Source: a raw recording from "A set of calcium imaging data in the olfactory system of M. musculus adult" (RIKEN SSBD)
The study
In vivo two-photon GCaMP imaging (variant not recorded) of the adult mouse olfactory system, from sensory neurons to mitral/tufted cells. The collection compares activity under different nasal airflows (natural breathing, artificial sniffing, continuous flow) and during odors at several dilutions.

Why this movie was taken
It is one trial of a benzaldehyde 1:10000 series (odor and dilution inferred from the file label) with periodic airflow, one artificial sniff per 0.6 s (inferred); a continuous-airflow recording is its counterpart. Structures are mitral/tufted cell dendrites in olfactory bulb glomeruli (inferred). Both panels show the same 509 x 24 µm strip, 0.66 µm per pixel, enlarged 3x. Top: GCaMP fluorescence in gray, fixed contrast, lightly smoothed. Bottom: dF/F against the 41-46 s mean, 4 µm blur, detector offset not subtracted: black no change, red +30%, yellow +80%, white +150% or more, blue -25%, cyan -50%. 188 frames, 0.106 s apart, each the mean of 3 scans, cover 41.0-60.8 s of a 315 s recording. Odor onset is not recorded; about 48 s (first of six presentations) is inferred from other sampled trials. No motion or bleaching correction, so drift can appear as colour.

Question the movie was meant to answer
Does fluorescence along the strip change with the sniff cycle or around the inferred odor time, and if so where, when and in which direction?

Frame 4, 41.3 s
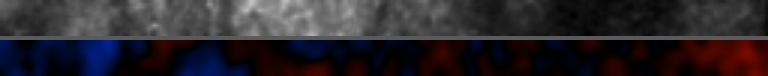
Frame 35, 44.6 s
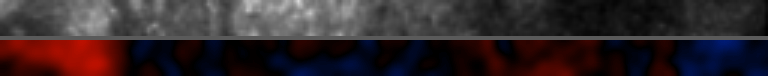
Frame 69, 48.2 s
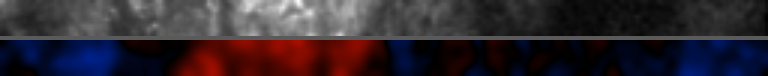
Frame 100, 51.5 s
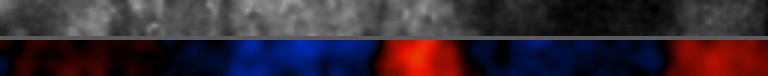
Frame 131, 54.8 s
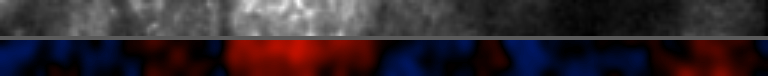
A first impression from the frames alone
The sniff transient may already be weakened one cycle before odor excitation appears. Frames: the transient expected near 48.7 s is barely above the mean in the line kymograph, and at 48.8 s the patch is slightly below its mean, just after a large transient at 48.1 s. The neighbour and dim neuropil are still near baseline and leap only at about 49.06 s. Inference: if real, suppression begins before the excited glomeruli are active, which argues against lateral inhibition from them. It would suit an airflow change at valve switching, or early odor action on the mechanically driven neurons. Other weak peaks occur without odor (near 45.0 s), so chance is a serious alternative.

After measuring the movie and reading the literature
Weak sniff signal just before the odor response
In one recording of the mouse smell centre, a patch that brightens with every artificial sniff brightened about 30% less than usual on the last sniff before a neighbouring patch responded to odor, but this was seen once and chance is the likeliest reason.

The test that would decide this, the last sniff before all six odor presentations with valve and flow records, could not be run: the clip holds one presentation and no stimulus trace.

A bright patch in this strip, presumably one glomerulus, brightens with every artificial sniff. During the first odor presentation its neighbour and nearby dim tissue light up while this patch and another at the right end lose most of their sniff signal. Does the loss begin one sniff early?

The weak sniff is real in the pixels. In one of 30 non-odor cycles, the last before excitation, the amplitude is 0.69, against 1.00 +/- 0.11 in the other 29 (minimum 0.82). All parts of the patch agree. The rise is ordinary at 48.52 s and the loss appears at 48.62 s. Frames straddle the usual peak, and motion, saturation and repeated frames are excluded. Changing the period, gamma or template leaves the short-window dip at or next to the lowest. Averaging three scans per frame affects all cycles alike; compression cannot be checked.

Several results go against giving it a cause. Outliers this large are not rare: 7 of 180 patch-cycles reach 2.6 SD, and this patch has one equally large upward at 41.8 s without odor. The right-hand patch, which the odor also suppresses, has a normal amplitude. It seemed to fall early, but that vanishes with a 0.002 s change in the fitted period, so I do not count it. Three other patches are too noisy to show whether they shared the loss.

The visible excited patches did not start it: they stay at baseline until 48.94 s. Excited glomeruli outside the strip could have. A uniform airflow drop would have reduced the right patch and dim tissue more than observed, by 2.4 window SD each; a changed sniff shape remains possible. Under continuous flow the dim tissue rises about 0.1 s sooner, but the loss at 48.62 s precedes even that by about 0.2 s, which weakens early odor as the cause.

I put chance at 55%, early odor action 20%, valve-related flow 18%. Only the weak cycle and its timing are seen; cause and repeatability are untested, and the continuous movie has no sniff cycles to compare.

The likely source, Iwata and colleagues 2017, could not be opened. The nearest paper opened, PMC8059884, reports that mitral/tufted suppression usually accompanies reduced input. Only the one-sniff lead would be new, and one event does not establish it.

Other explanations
1. Odor acting early on this patch, via receptors or early inhibition (about 20%). FOR: normal rise then curtailed peak; with continuous flow the dim tissue half-rises about 0.10 s earlier (48.912 against 49.015 s), so odor may reach the nose before the next sniff if the trials share a clock. AGAINST: the loss at 48.62 s is about 0.2 s before the first excitation even under continuous flow, and calcium lag pushes arrival earlier; G5, also suppressed by the odor, keeps its amplitude, and its late deficit depends on the fitted period.
2. Flow change at valve switching (about 18%). FOR: would precede odor. AGAINST: a uniform 31% loss predicts -0.19 in G5 and -0.11 in dim tissue; observed -0.09 and +0.02, each 2.4 window SD off. Changed sniff shape or patch-specific flow sensitivity is not excluded.
3. Lateral inhibition from the visible excited patches (under 3%) cannot start the loss: they are at baseline until 48.94 s. Excited glomeruli outside the 24 µm strip, or early interneuron activity, remain possible, so the original argument against lateral inhibition is only partial.
4. Processing artefact (about 4%). Averaging three scans into 0.106 s frames can flatten a peak by up to one bin's worth, but all cycles share it and samples straddle this peak. Video compression and spatial smoothing cannot be checked without the raw scans; a one-cycle dip confined to one patch is not their expected form (inference).

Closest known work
Nearest opened: PMC8059884 (passages): suppressive mitral/tufted calcium responses are nearly always accompanied by suppressed glutamate input. Same: odor suppression in M/T glomeruli, pointing to input. Different: no report seen of suppression one sniff before neighbouring excitation. What would be left as new is only that timing, which one event does not establish.
PMC6597857 (opened, passages): artificial inhalation with two-photon imaging; inhalation-linked suppression is rare and its detection depends on baseline activity.
PMC13116878 (opened, passages): airflow-driven basal glomerular activity and inhibited glomeruli; summarises Iwata 2017 as airflow responses in about 50% of glomeruli at sensory axons and 80% at mitral dendrites.
PMC7378796 (opened, passages): sniff-locked calcium lags spikes by 75-100 ms; used for timing only.
PMC7335155 (opened, passages): odor antagonism in sensory neurons; mixtures, not airflow activity.
PMC6367436 (not opened; abstract opening): lateral inhibition is sparse.

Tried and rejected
Missed-peak sampling: samples straddle the peak. Motion: none before the odor; shifts near -100 px from frame 77 are registration misled by the bright response. Saturation and repeated frames: none. Refractoriness: no lag-1 correlation (0.00 and 0.07). Uniform flow drop: fits G2 but not G5 or dim tissue. G5 late deficit as supporting evidence: withdrawn, since it depends on the fitted period; the phase figure of 255 against 267 +/- 7 ms carries the same caution. Column-wise 4-frame means in G2 are not consistently below the pre-odor minimum (-1.4, -1.8, -1.5 against -1.9, -1.5, -1.5). The G2 phase comparison was unusable because the controls wrapped.

